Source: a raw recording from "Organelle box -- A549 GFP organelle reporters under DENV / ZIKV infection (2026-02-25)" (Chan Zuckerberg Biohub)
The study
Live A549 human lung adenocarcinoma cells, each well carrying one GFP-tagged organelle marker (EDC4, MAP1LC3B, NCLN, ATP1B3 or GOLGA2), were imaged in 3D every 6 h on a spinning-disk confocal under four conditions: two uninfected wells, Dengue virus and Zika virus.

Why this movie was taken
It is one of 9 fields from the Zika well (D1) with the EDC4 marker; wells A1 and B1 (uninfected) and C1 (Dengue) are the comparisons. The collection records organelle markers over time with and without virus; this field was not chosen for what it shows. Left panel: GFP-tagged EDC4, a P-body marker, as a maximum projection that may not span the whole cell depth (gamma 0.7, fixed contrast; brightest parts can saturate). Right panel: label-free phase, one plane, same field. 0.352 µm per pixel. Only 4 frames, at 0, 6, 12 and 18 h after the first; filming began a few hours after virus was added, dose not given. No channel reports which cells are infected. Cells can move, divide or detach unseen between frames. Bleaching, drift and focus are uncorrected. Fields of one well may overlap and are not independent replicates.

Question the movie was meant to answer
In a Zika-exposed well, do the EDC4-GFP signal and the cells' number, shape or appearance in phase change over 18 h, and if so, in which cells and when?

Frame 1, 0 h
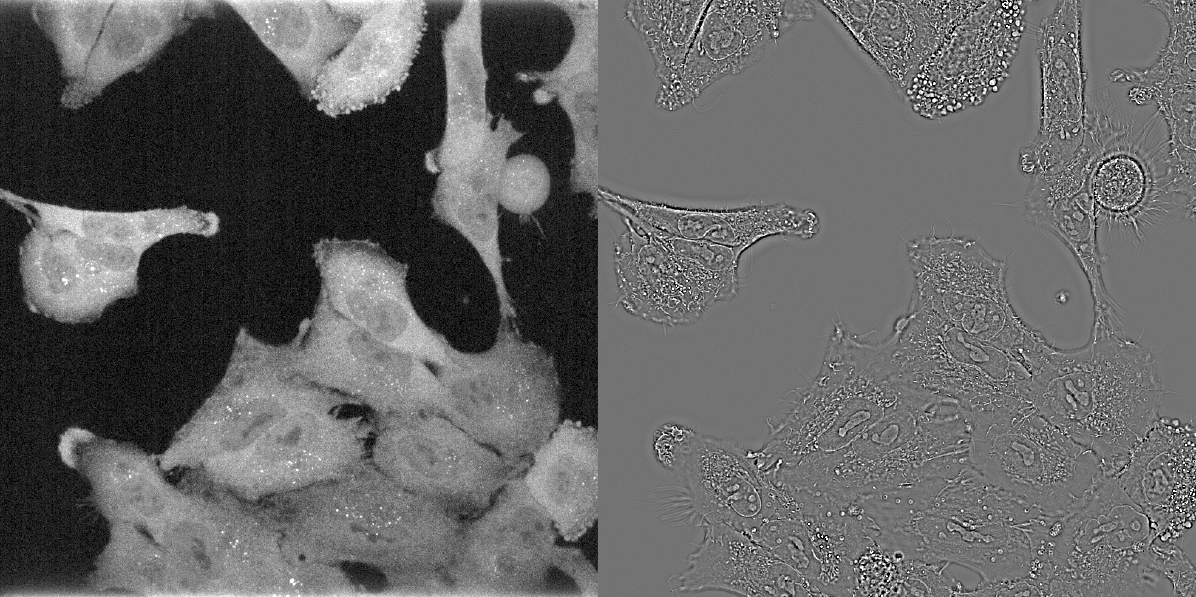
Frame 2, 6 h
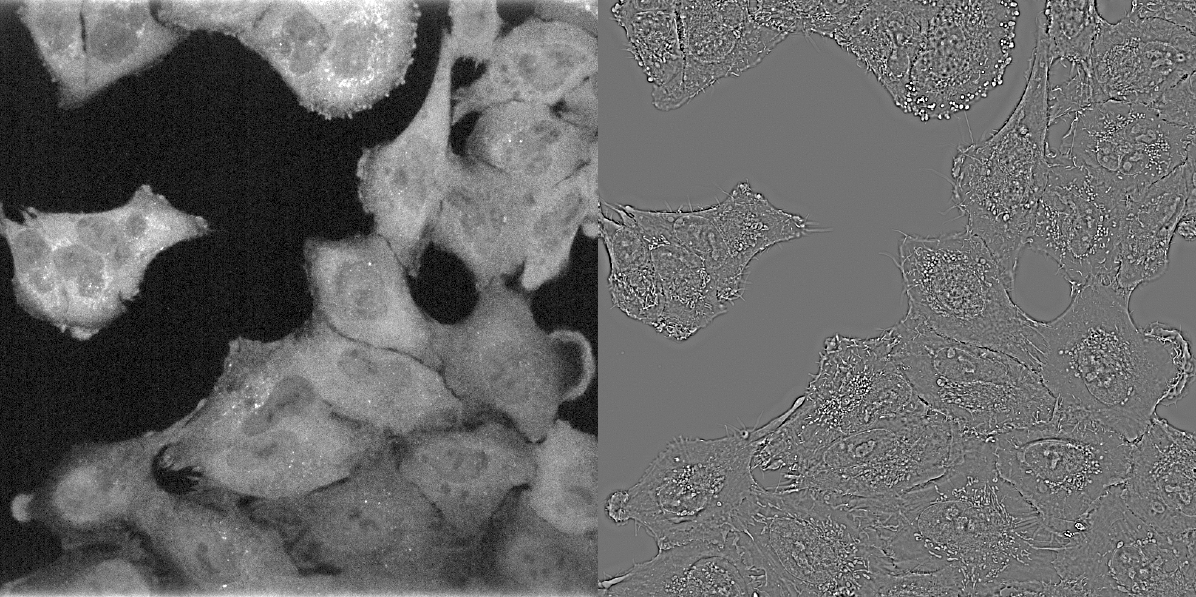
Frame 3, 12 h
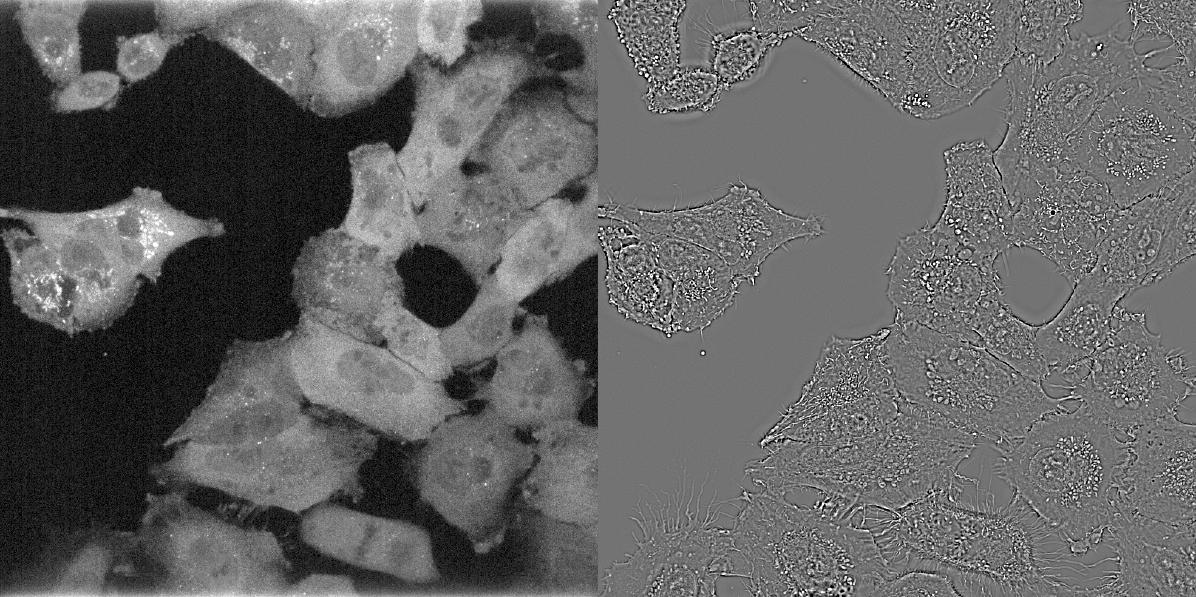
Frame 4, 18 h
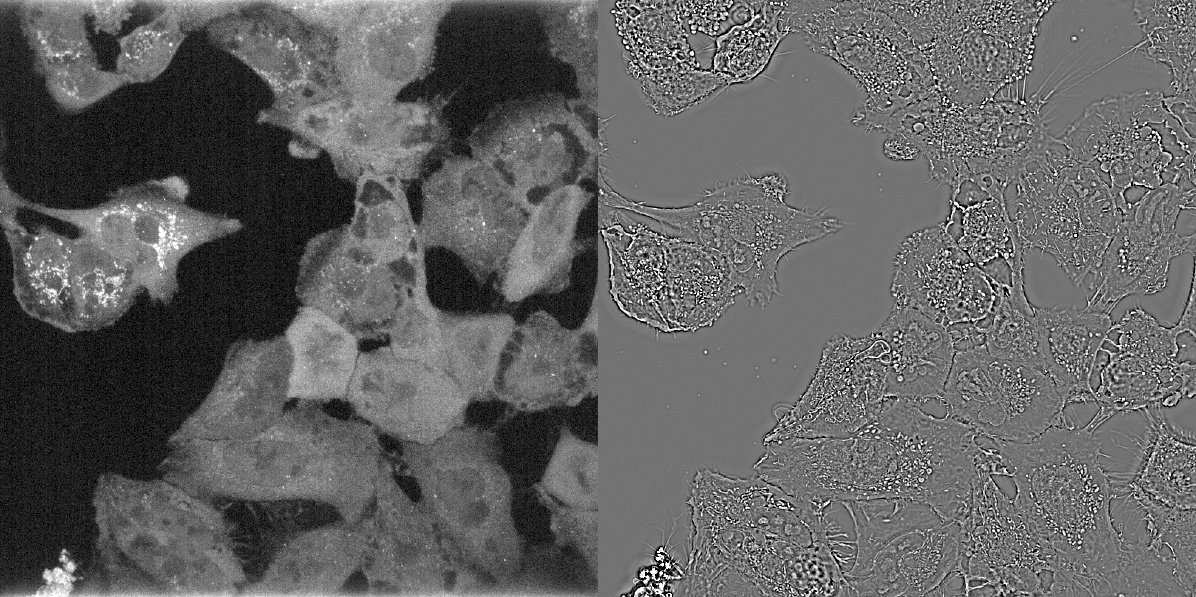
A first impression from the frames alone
EDC4-poor pockets with sharp phase rims become widespread between 12 and 18 h. Seen: at 12 h the island cytoplasm has only small dark gaps. At 18 h several separate cells have sharply bounded pockets excluding EDC4, matched in phase by bright, high-contrast rims and crossed by thin strands. Known: Zika causes massive ER-derived vacuolation in several human cell types [PMC9555206]. Inference: appearance in many non-adjacent cells within one interval suggests a shared trigger or a common stage of infection, and the notes report similar pockets in two other fields of this well but in none of three uninfected fields. Medium exhaustion, osmotic change or a well effect could do the same.

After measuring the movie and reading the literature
Clear pockets in some Zika-exposed cells by 18 h
By 18 hours of filming, about 4 of roughly 25 human lung cells in one Zika-exposed field had sharply outlined clear pockets, seen also in two other fields of that well but in none of two uninfected fields and one dengue field; they resemble vacuoles already known from Zika infection, but the cause and whether each pocket is inside a cell are untested.

What cannot be settled comes first. Nothing marks which cells are infected, there is one Zika well, and neither z-sections nor a membrane marker is available. The one test of enclosure that I could run, residual GFP inside pockets, failed: pocket values overlap those of narrow clefts in comparison fields.

Within those limits the observation is real but smaller than stated. At 18 h, 4 of about 25 cells in the main field, counted by eye and unblinded, have clear GFP-poor pockets with bright phase rims; 2 more are doubtful. They are two central cells, one upper-right cell with a curved pocket and a right-hand cell with a scalloped, septated band. The same regions show only small gaps at 12 h. The lower island does not support 'widespread'.

Such pockets appear in 2 of 2 further Zika fields and, by eye, in 0 of 2 uninfected and 0 of 1 dengue fields. Dark enclosed objects with contrasted phase rims rise from 3 to 14, 3 to 11 and 7 to 17 in the Zika fields between 12 and 18 h; comparison fields end at 5, 2 and 5, and the hits inspected there are mostly clefts. Tiles holding an object rise to 9/53, 9/68 and 13/54, against 3/65, 2/72 and 2/70. High-contrast phase texture rises to 8-13% of cell area, against at most about 2%.

One result goes against the GFP part of the claim: without the phase-rim criterion, the area of GFP-dark enclosed objects hardly changes in the main field, falls in ZIKV_8 and is similar in the other wells. The sharp phase rims carry the difference, and the criteria were chosen after viewing the images.

The likeliest explanation is late Zika vacuolation, about 55%. One ZIKV_5 cell holds round closed vacuoles already at 12 h, which supports vacuoles but argues against a single synchronous onset. Crescents beside rounded bodies in ZIKV_8 and septated pockets in the main field fit spaces between contracting or overlapping cells equally well. A well effect remains possible. Projection cannot make the rims seen in the separate phase plane, but it hides whether pockets are enclosed.

The nearest paper opened, PMC9555206, describes Zika vacuoles in neural progenitors and cites massive vacuolation in three other human cell types; the primary report could not be opened. The record has no paper. What is left as new is modest: a similar change, bracketed in time, in live A549 cells. The archive's z-stacks and its NCLN and ATP1B3 wells could test topology and membrane.

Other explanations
1) Spaces between contracting or overlapping cells, or cell-in-cell crescents: about 30% as the main explanation. For: crescents beside rounded granular bodies in ZIKV_8, polygonal and septated pockets in the main field; several ZIKV_8 objects near background (residual 0.06 at 320,74 and 277,108); unchanged total GFP-dark area. Against: round closed vacuoles in one ZIKV_5 cell. A mixture is plausible. This too could be virus-driven.
2) Well effect, osmotic change, medium exhaustion or light damage without virus: about 13%. For: a single Zika well. Against: absent in A1, B1 and C1 fields with the same frame spacing and equal or higher cell cover at 18 h (0.80-0.87 against 0.63-0.84), so crowding is unlikely.
3) Focus, display or projection artefact: about 2% for the pockets themselves. Each clear pocket is seen in both GFP and a separately acquired phase plane, beside cells that look normal. Projection cannot create the phase rims, but it hides whether cytoplasm lies above or below a pocket, and can merge overlapping cells.
4) Endosomal, macropinocytic or lysosomal vacuoles instead of ER: a subdivision of the leading explanation, untested; EDC4 and phase cannot tell.

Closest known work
Nearest opened: PMC9555206 (passages): Zika vacuoles in human neural progenitors, and a statement that massive vacuolation with paraptosis-like death was reported in HeLa, foreskin fibroblasts and astrocytes. Same: virus and vacuolation. Differs: cell type, electron microscopy. Left as new: only the same kind of change, in live EDC4-GFP A549 cells, with a 6-h time bracket.
PMC6971992 (opened, passages): review; time-lapse and electron microscopy of ER-derived vacuoles in Zika-infected cells. Differs: no A549 in the passages read.
PMC9431523 (opened, passages): Zika in A549, MOI 1; impedance falls from about 24 h with rounding. Differs: no vacuoles mentioned in the passages read.
PMC5470047 (tried, not in the open collection): the primary vacuolation report, known here only through the first two; whether it includes A549 was not checked.
PMC7508361 (not opened, abstract opening only): Zika in human myoblasts, caspase-independent effect.
Two searches aimed at A549 found no such report; limited.

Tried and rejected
GFP-only counts and areas did not separate the wells and are reported as contrary evidence. Three rim thresholds (40, 45, 50) were tried; at each, all three Zika fields exceeded all three comparison fields at 18 h in count (17,12,19 against 5,3,6; 14,11,17 against 5,2,5; 8,10,16 against 2,1,4). The criteria were set after seeing the images, so these counts describe the fields and are not an independent test. Residual GFP as a vacuole-versus-gap test failed. The sampled point for the scalloped band (512,370) missed its dark part. A check printed nothing (probably timed out); rerun as a check. A check listed a folder 'other9' that I had not opened; origin unknown and beyond the five-movie limit, so not used. Cell counts are by eye, unblinded. The first reader cites three uninfected fields; I tested two.

